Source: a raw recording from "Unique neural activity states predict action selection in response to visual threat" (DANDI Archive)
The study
Behaving adult Drosophila were repeatedly shown a looming visual object, a model of an approaching threat, during volumetric two-photon calcium imaging. The authors ask how a visual threat affects activity across the brain and how brain state relates to the action the fly then takes.

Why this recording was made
To sample activity in the central brain, with the optic lobes at either side. GCaMP6f brightens with neural calcium. Left panel: fluorescence, fixed contrast. Right panel: dF/F against the first 1.5 s, orange up, blue down, black zero, range ±4%. The clip averages 197 presentations, not a single trial, in 0.1 s steps (0.2 s Gaussian weighting) from 0 to 7 s, 71 frames. Loom: 2.0 to about 3.0 s, alignment good to about 0.5 s; repeats about every 7.6 s. Volumes took 0.532 s (fitted). Planes 3-32 of 49 (150 µm depth) are averaged; single cells are not resolved. Pixel 1.31 µm. Slow drift was removed, motion was not corrected. Mottling is photon noise; paired orange and blue edges can be brain movement; an even change outside the brain is probably stray screen light. Fly movements are not in the file; orientation may be rotated or mirrored.
Question: does average fluorescence change around the loom, and if so where, when and in which direction?

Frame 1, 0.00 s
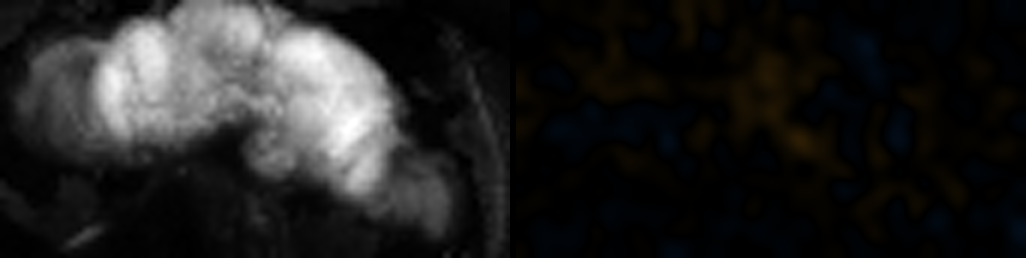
The adult fly's central brain fills the middle of the view, its two hemispheres of densely packed neuropil joined across the midline and flanked by dimmer tissue that is probably optic lobe. Resting GCaMP6f brightness differs between regions, but this reflects indicator expression, neuropil density and depth as well as calcium, so brighter tissue is not necessarily more active.

In other work, looming-sensitive visual projection neurons such as LC4 and LPLC2 combine motion and expansion signals in the optic lobe and send axons to optic glomeruli in the lateral central brain. There they drive descending neurons, including the giant fibre, that trigger escape; arousal and walking can also change activity brain-wide. The experiment asks whether an expanding object shifts population calcium, and whether any shift stays in visual territory or spreads.

For now the brain is between threats, two seconds before the loom and about 4.6 s after the previous one ended. Departures from baseline are faint and patchy, with a slight excess near the midline and similar mottling outside the brain, so no regional response stands out. Because this moment falls within the reference window, near-zero change is expected, and any lingering effect of the previous loom could be hidden in the baseline.

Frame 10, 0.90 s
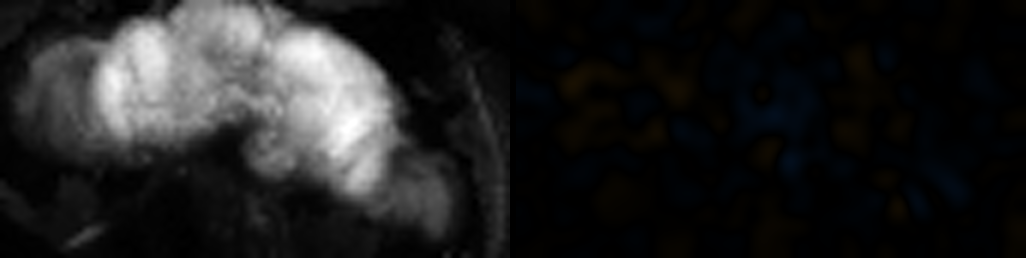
The brain remains at its between-threat baseline, and no region shows a sustained calcium change. The faint midline excess noted at 0 s fades by about 0.4 s, and a similarly faint deficit sits there by 0.6 to 0.9 s, while weak patches elsewhere in both hemispheres keep changing sign and place.

Because dF/F is measured against the mean of this same window, a region that starts slightly above zero must fall below it later, so the midline reversal does not by itself show inhibition. It could be the tail of a slow decline after the previous loom, since GCaMP6f itself usually clears within about a second and only prolonged activity would last this long. Photon noise or slight brain movement explains it equally well, as the change is only a small fraction of the ±4% range. These fluctuations give a rough noise floor: a loom response should exceed them, persist and follow anatomy.

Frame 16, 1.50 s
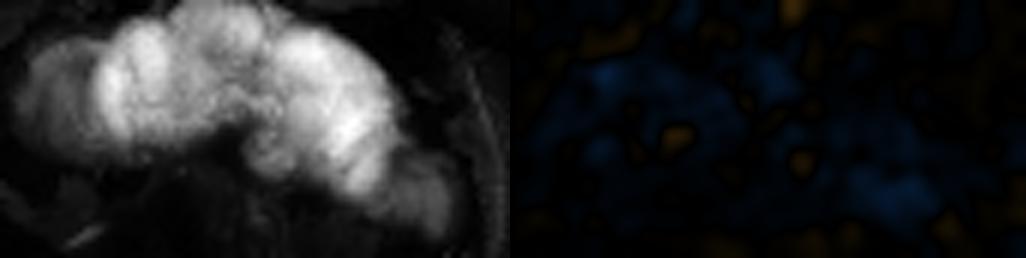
Calcium-dependent fluorescence begins to sag weakly across much of the brain late in this interval. The decline is clearest where one hemisphere meets its probable optic lobe, deepening from about 1.2 s to 1.5 s, and by 1.5 s fainter deficits cover much of both hemispheres. Small spots of excess remain near the inner margin of each hemisphere but shrink. Outside the brain the change is mixed in sign, which argues against a uniform shift in stray light.

The sag is still a small part of the ±4% range, only slightly above the earlier fluctuations. The nominal loom is 0.5 s away, so this could be a slow fall in activity between threats. However, alignment error, temporal smoothing and half-second volumes could bring a loom-related change this early. Slight brain movement is another possibility, especially at the tissue edges. Inhibition or anticipation of the regularly repeated loom would be guesses; persistence past 2 s will be more informative.

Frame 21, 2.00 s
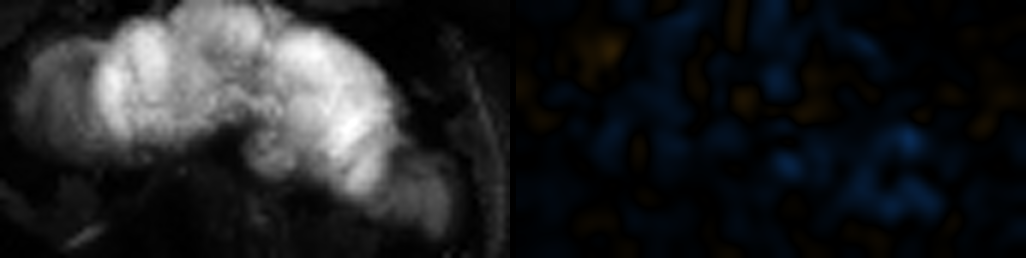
The brain reaches nominal loom onset with no rise in calcium signal that would mark a visual response. The weak sag persists and is now more uneven: it stays strongest along the lateral edge of one hemisphere, where it meets its probable optic lobe, while in the other hemisphere it breaks into patches. Both small excesses near the inner margins have gone, one fading and the other turning into a slight deficit.

Half a second of persistence at the lateral border makes pure photon noise less likely there, although the temporal smoothing links neighbouring frames. A slow decline in activity between threats remains possible. From about 1.7 s, however, faint excess grows beside deficit near the midline and at the opposite hemisphere's outer edge, a pairing that slight brain movement could produce. One-sidedness is no evidence of a visual response either, since the expanding object has barely begun and timing is uncertain by about half a second.

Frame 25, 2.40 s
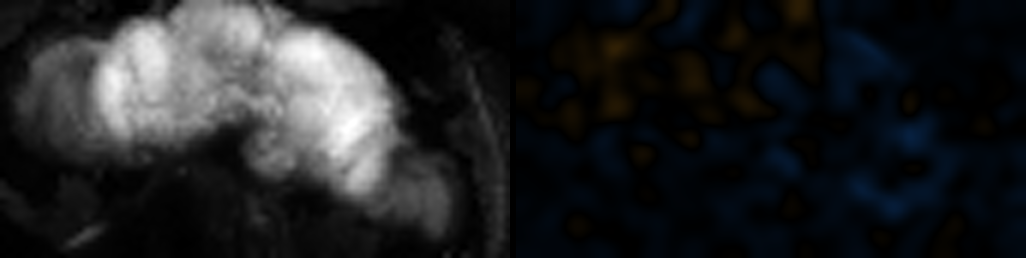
Calcium-dependent fluorescence is now diverging between the two hemispheres, still weakly. One hemisphere climbs from its slight sag to a slight excess: the faint rise already present where it borders its probable optic lobe broadens from about 2.1 s, then patches spread inward toward the midline by 2.4 s. The other hemisphere stays below baseline, although its lateral deficit, the strongest feature at 2 s, is softening.

The object is now expanding, so the gain at the optic-lobe border could be early input from looming-sensitive projection neurons, and the inward patches its spread. I would not yet call it a response. It grows out of a patch that predates nominal onset, remains small on the ±4% scale and reaches past the tissue edge. A thin deficit also follows the opposite hemisphere's outer margin. Gain on one side with loss along the other rim is what a slight sideways brain shift would produce, perhaps from the fly bracing or moving.

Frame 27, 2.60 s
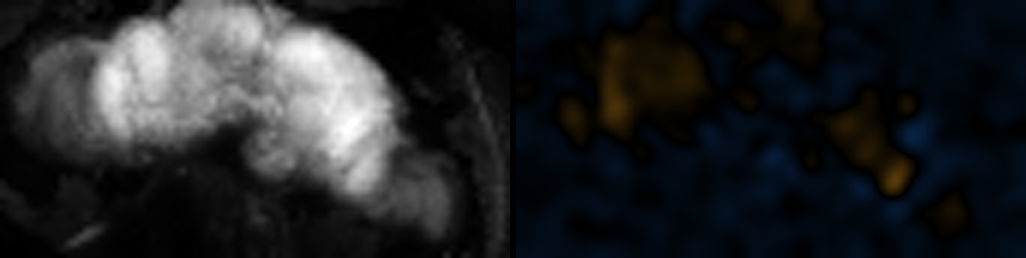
Calcium-dependent fluorescence is now rising in the lateral central brain on both sides, the first pattern here that resembles a loom response. In the hemisphere that rose first, scattered patches merge into a compact domain, strongest in a band beside its probable optic lobe. The opposite hemisphere reverses: a spot beside its own optic lobe turns positive by 2.5 s, then strengthens and joins a streak reaching inward by 2.6 s. Small gains also appear in both probable optic lobes, while tissue near the midline stays flat or slightly low.

This paired lateral pattern, midway through expansion, fits visual projection neuron terminals in the optic glomeruli and their targets, though neither can be identified at this resolution. It weakens my sideways-shift explanation from 2.4 s, although the deficit persisting at the second hemisphere's outer edge still allows some movement. The faintly negative surroundings argue against brightening by stray light. The rise remains well below 4%, and timing uncertainty prevents ranking the two sides' latencies.

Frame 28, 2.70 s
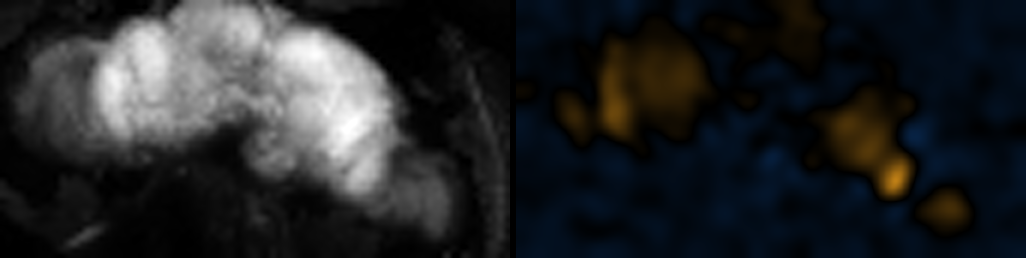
The loom-related calcium rise is now strengthening quickly on both sides, most of all in the hemisphere that joined second. There the compact spot beside the optic lobe roughly doubles in 0.1 s and becomes the strongest signal in the brain, while the streak reaching inward from it fills out into a broader domain. The adjoining probable optic lobe brightens too. The first hemisphere gains more modestly within much the same outline, its lateral band still strongest.

A focal peak at the optic lobe border, with signal in the lobe and further inward, is what converging visual projection neuron terminals and their central targets would probably produce as the object expands. The deficit at this hemisphere's outer edge barely changes while the spot climbs, so brain movement explains the rise less well. Smoothing and half-second volumes blur the true speed, so I cannot order lobe, border and central brain as a relay.

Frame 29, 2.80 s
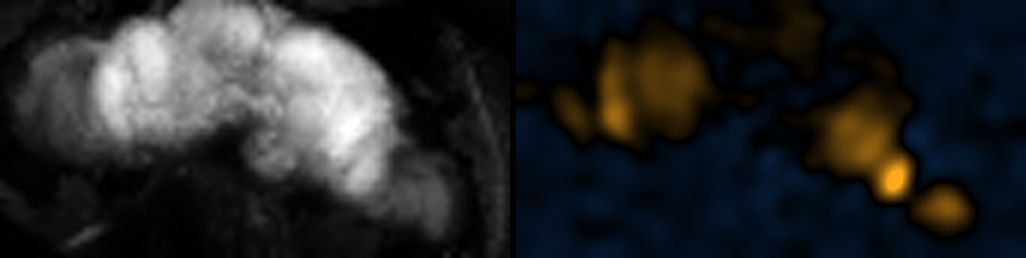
The loom response keeps climbing on both sides. Calcium signal at the compact focus beside the second hemisphere's optic lobe reaches the +4% display ceiling; its unclipped fluorescence is already about 6% above baseline. The adjoining optic lobe and the broader central domain also strengthen clearly, and the focus and domain now merge more fully. The first hemisphere climbs with them: its lateral band and inner domain each grow by more than half in 0.1 s, and in dF/F the band gains nearly as much as the second hemisphere's central domain. Faint excess persists near the midline.

Because these regions intensify largely within fixed outlines, and the small deficit at the outer edge does not deepen, growing neural activity explains the change better than tissue sliding. Looming-sensitive inputs probably recruit more strongly as the object's edges accelerate, with the focus perhaps being a glomerulus where many of their terminals converge. The focus could mark the side facing the object more directly, but unequal sampling of the two sides by the imaging planes could produce the same asymmetry. Averaging hides whether individual looms evoke consistent or variable responses.

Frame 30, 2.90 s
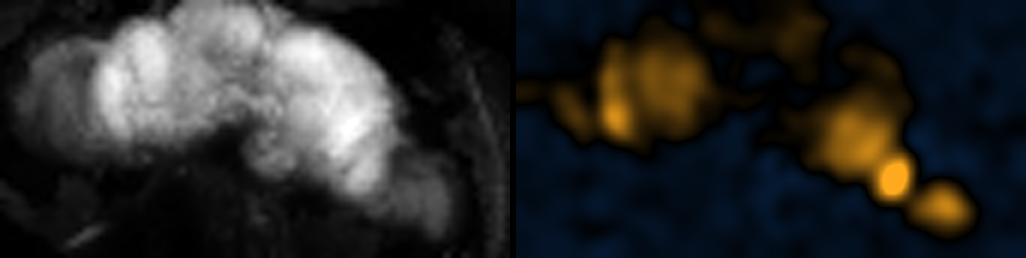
The loom response is still building near the end of expansion, and both hemispheres share in it. Every responsive region grows by roughly a third to a half in 0.1 s: the first hemisphere's lateral band and inner domain about as steeply as the second hemisphere's focus and central domain, with the second optic lobe gaining most in proportion. The focus, now about 8% above baseline in its unclipped fluorescence, exceeds the display ceiling over a wider area, which need not mean that more tissue has been recruited. The central domain is strongest on the side nearest the focus, while the midline excess stays faint.

Lobe and focus remain separate peaks with a weaker stretch between them, as expected if synapse-rich neuropils are joined by axons that contribute less signal, although that tract is not resolved. The surroundings have been dimming evenly since about 2.4 s and are now about 3.5% below baseline, probably because a dark expanding object cuts stray screen light. This works against the rise, most of all in dim tissue such as the optic lobes, so brightening by screen light cannot explain it. GCaMP6f also lags and accumulates calcium signals, so this climb could reflect sustained firing as well as accelerating input.

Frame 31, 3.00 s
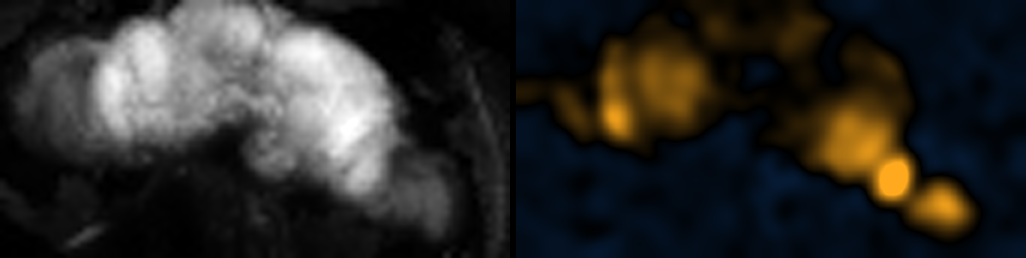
The loom response is still growing at nominal end of expansion, but the climb is slowing on both sides. In the second hemisphere, calcium signal in the central domain and probable optic lobe rises by about another 15 to 20%, bringing both peaks close to the display ceiling, and the focus gains a little over a tenth to reach about 9% above baseline in its unclipped fluorescence. The first hemisphere slows in much the same way, its lateral band and inner domain gaining about 10 to 15%, although its optic lobe has nearly levelled off. Weaker signal spreads into the second hemisphere's outer central brain and a little toward the midline.

Lobe, focus and central domains rise together, as expected if visual drive continues to reach the central targets, but their shared time course cannot show which drives which, nor that either side's input ends first. The even dimming of the surroundings stopped deepening at about 2.9 s and is now easing, so the object on the screen has probably reached its greatest extent. Because the indicator lags that change, neural firing may already have peaked even where fluorescence is still climbing.

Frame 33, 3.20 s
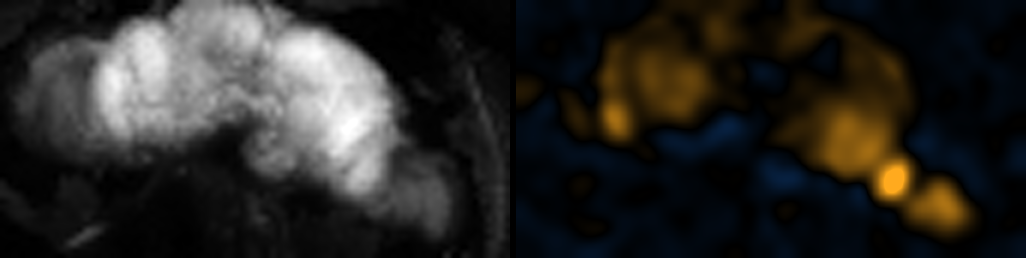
The loom response has passed its peak across the main visual territory on both sides. Lateral band, inner domain, focus, second optic lobe and central domain all begin to lose calcium signal after 3.0 s, slowly at first and faster after 3.1 s. The focus still exceeds the display ceiling, but its unclipped fluorescence has fallen from about 9% to 7% above baseline, so it turned over with the rest.

Calcium is probably being cleared as visual drive weakens once expansion stops. Because GCaMP6f lags, firing probably declined earlier, and adaptation during the loom could contribute. Stray light cannot cause the fall: the surroundings are brightening evenly back toward baseline while the neuropils dim.

Not all tissue follows: faint excess across the second hemisphere's outer central brain persists and fills in slightly. That small gain could be slower recurrent or behaviour-related activity, but it is no larger than returning screen light would add. A deficit is also deepening along the brain margin between the hemispheres, so slight movement may contribute. This is not clear evidence of inhibition.

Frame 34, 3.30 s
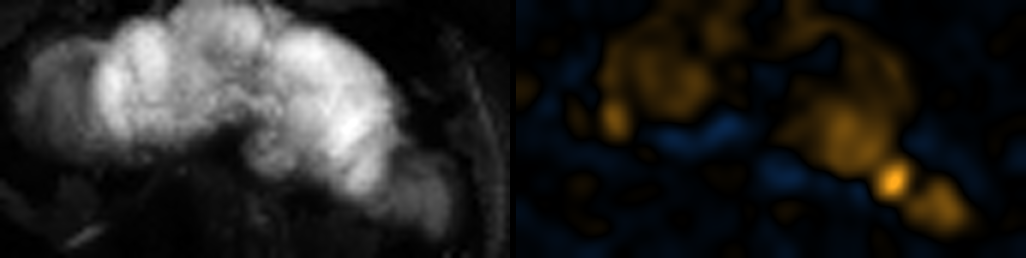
The loom response is now collapsing almost everywhere it appeared. In the second hemisphere, the optic lobe, the central domain and the focus between them each lose roughly a third of their calcium signal in 0.1 s, and only a small core of the focus still reaches the display ceiling. The first hemisphere's lateral band and inner domain dim too, and the faint excess in its adjoining optic lobe largely disappears.

Such a quick fall, with signal nearly halving between 3.1 and 3.3 s, suggests that drive to these neuropils has dropped sharply rather than tapering; temporal averaging blurs it, so the true fall could be quicker. The focus stands out longest because it started highest, not because it declines more slowly. Lobe and central domain decline together, giving no sign that central activity outlasts visual input there.

The outer-rim excess of the second hemisphere changes less, which leaves a slower component possible. Along the margin between the hemispheres, however, the deficit deepens by about half as the response drains away. Excess on the outer rim facing loss on the opposite margin is what a small brain shift would produce, though reduced activity there is not excluded.

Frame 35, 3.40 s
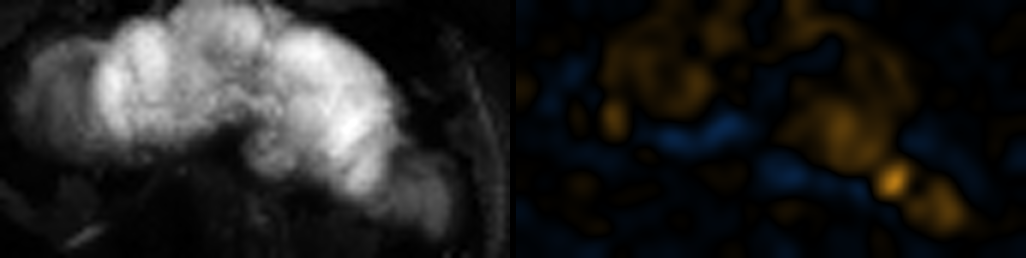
The loom response keeps draining from all the neuropils that carried it, and the focus beside the second hemisphere's optic lobe has now fallen below the display ceiling, to roughly 3%. With its core readable again, the focus has lost at least a quarter of its calcium signal in 0.1 s, similar to the roughly one-third loss in the adjoining lobe and central domain. That supports the view that the focus stood out longest because it peaked highest, not because its neurons kept firing.

Similar fractional losses are what shared clearance of calcium and indicator would produce once visual drive stops, although temporal smoothing blurs true decay rates. The first hemisphere dims too, with its lateral spot outlasting the rest of the band. The second hemisphere's outer rim also weakens, making a separate slower component there less convincing. Deficits along the brain margin broaden slightly toward the focus; slight movement could explain them, so they do not establish inhibition.

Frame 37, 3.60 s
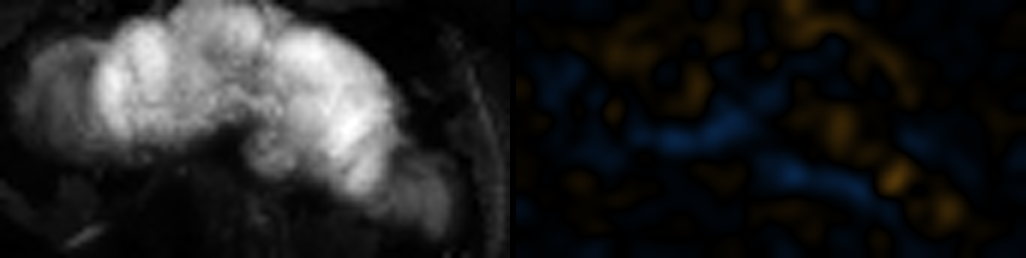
The loom response is nearly spent: calcium signal at the focus beside the second hemisphere's optic lobe falls from about 3% to between 1% and 1.5%, roughly halving in 0.2 s. The adjoining lobe fades at a comparable pace, while the central domain shrinks to a narrow remnant where it had been strong. The first hemisphere's lateral spot, which had outlasted its band, now dims too. Continued clearance without strong new visual drive would explain this shared decay.

The excess along the second hemisphere's outer rim barely changes, so my 3.4 s doubt about a slower component there was premature. But the deficit along the brain's opposite margin also persists, extending into a more continuous band toward the focus and spreading inward near the midline. Opposed rims like these could come from a slight brain shift, perhaps as flies react, now less masked by the fading response. Reduced neural activity remains possible, but these margins cannot establish it.

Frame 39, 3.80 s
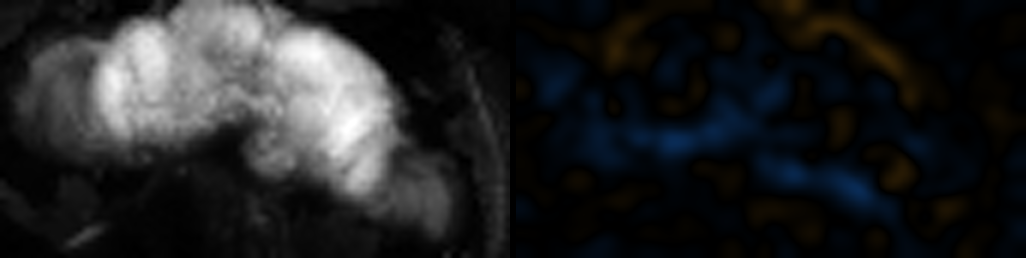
The loom response has almost gone, and what remains of the average pattern is now mostly deficit. Calcium signal at the focus beside the second hemisphere's optic lobe roughly halves again to well under 1%, the adjoining lobe is barely above baseline, and the central domain is reduced to a faint remnant with slightly negative tissue around it. The first hemisphere's lateral spot is nearly lost too. This steady fading, slower in absolute terms as the signal gets smaller, fits clearance with little new drive.

The outer-rim excess sharpens on both hemispheres while the opposite margin stays negative, the deficit strengthening near the focus. Thin, opposed rims on both sides favour a small whole-brain shift, weakening my suggestion of slow recurrent activity at the outer rim. Weak deficit also spreads through the first hemisphere's interior and optic lobe, where an edge shift explains less. Reduced activity, possibly inhibition or a post-loom undershoot, or a change in depth could produce that.

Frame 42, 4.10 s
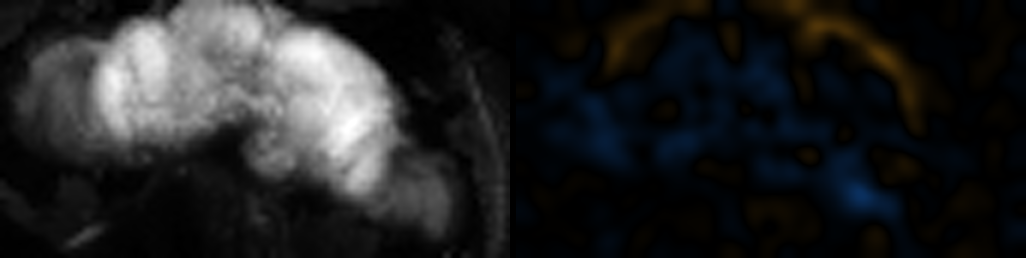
The loom response has given way to a weak, broad deficit, with only a trace of excess left at the second hemisphere's focus and its central domain nearly gone. Visual drive has probably ended, and the remaining excess is still clearing. The first hemisphere's deficit changes form: its band along the brain margin softens, while the interior becomes more evenly negative as small islands of excess there shrink. That spread through the interior is hard to explain by edges moving sideways, so slightly reduced activity, perhaps inhibition or a post-loom undershoot, remains possible. A small depth shift could mimic it.

Movement still explains the margins best. The second hemisphere's outer rim brightens and lengthens toward its optic lobe, while the opposing deficit contracts into a stronger patch beside the focus and reaches inward. Local suppression there is conceivable, but at a tissue edge it cannot be separated from displacement. The reorganisation is gradual and well below the loom peak.

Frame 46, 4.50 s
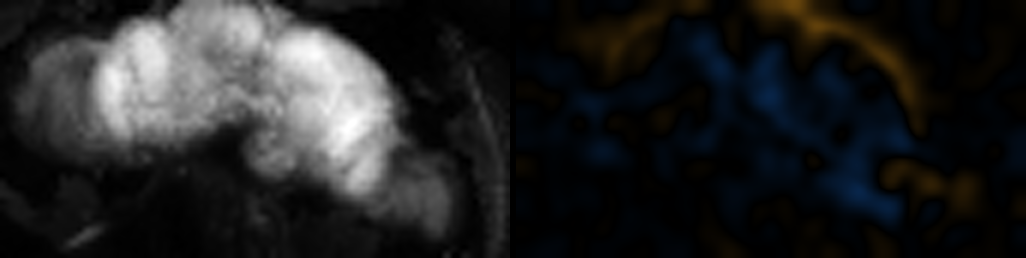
The weak post-loom deficit is shifting from the first hemisphere to the second. In the first hemisphere and its optic lobe, calcium-dependent fluorescence drifts back toward baseline, and by 4.5 s small islands of slight excess reappear inside. In the second, loss deepens gradually from about 4.2 s into a band running from near the midline toward the optic lobe, while the strong patch along the margin beside the focus softens.

This band covers some tissue that carried the strongest response, so a post-loom undershoot or inhibition is possible. But it also reaches tissue near the midline that responded little, and it runs beside a persistently positive outer rim, so slight tilt or depth movement remains at least as plausible.

My 4.1 s view that excess near the focus was simply clearing needs correcting: it persists and extends weakly into the optic lobe and just beyond. That could be slow residual activity, but displacement fits its overrun past the tissue edge.

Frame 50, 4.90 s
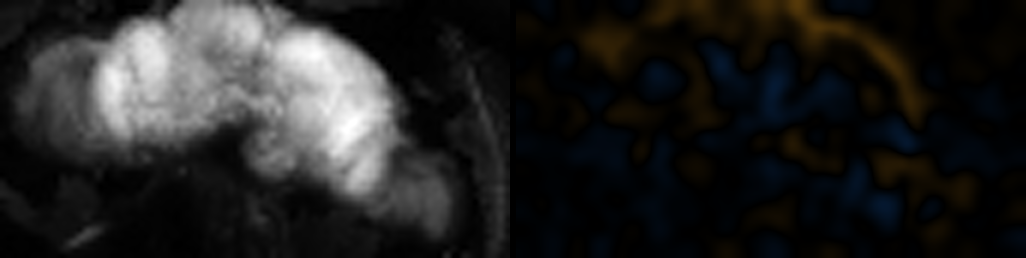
The weak post-loom deficit is now lifting in the second hemisphere, as it did earlier in the first, and interior tissue on both sides is drifting back toward baseline. The band from near the midline to the optic lobe fades and breaks into patches. Between them, a spot of slight excess lengthens into a small arc from about 4.7 s. In the first hemisphere, similar islands enlarge and begin to link. All remain close to the early noise floor, so I would not call them renewed activity.

The outer-rim excess, by contrast, barely weakens. A single sideways shift should let rim and interior relax together, so the interior deficit probably has a partly separate cause. Recovery from a brief post-loom undershoot or inhibition would fit, but so would a depth or tilt change easing while lateral displacement remains. The excess at the second optic lobe also persists, slightly dimmer and more diffuse, with no sign of a second visual response.

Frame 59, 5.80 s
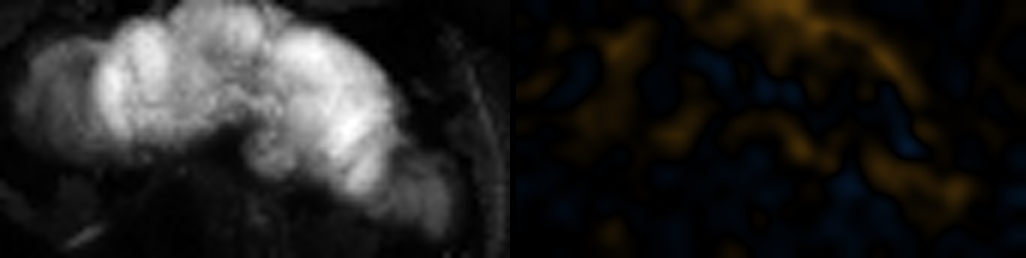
The brain stays in its weak post-loom state, with no new visual response, but its recovery is not smooth. My 4.9 s reading of a steady drift back to baseline was premature. Deficit near the midline lifts by 5.2 s, yet weak loss then forms an arc inside the first hemisphere and spreads through the second hemisphere's interior at about 5.4 to 5.6 s. Both patches fade by 5.8 s, leaving a narrow deficit at the second hemisphere's lateral border.

Near-simultaneous reversals on both sides could reflect small, shared changes in activity or arousal, but they remain close to the noise floor and do not retrace the loom response.

The outer-rim excess persists, and slight excess now also lies along parts of the opposite margin. That weakens a simple sideways shift; depth or tilt change fits better. The second optic lobe's excess strengthens slightly, so slow residual activity there remains possible, though displacement is not excluded.

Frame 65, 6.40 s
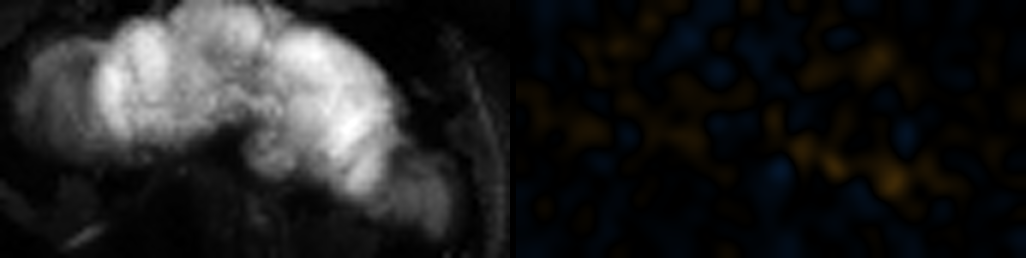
The brain is returning to its between-threat baseline, as the long-lasting outer-rim excess finally breaks up. In the second hemisphere, the rim barely changes until about 6.1 s, then fades and fragments by 6.4 s. Excess in the adjoining optic lobe and the first hemisphere's outer tissue also weakens, leaving small patches of mixed sign close to the early noise floor.

Rim and lobe relaxing over the same period would fit the brain settling back to its resting position or depth, perhaps as behaviour provoked by the loom ends. That makes residual activity confined to the second optic lobe less convincing, although a shared slow decline in activity is possible. Because looms repeat about every 7.6 s, the average should approach the next trial's reference level around now.

Weak excess persists along the opposite margin and collects near the former focus, where it reaches about 0.7%. It does not relax with the rim, so the sideways shift that accounts for the rim explains it poorly. Slow residual activity at the focus is possible, but the excess is far below the loom peak, only a few times the early fluctuation there and matched by patches elsewhere, so noise or a depth change could also produce it; it is not renewed visual drive.

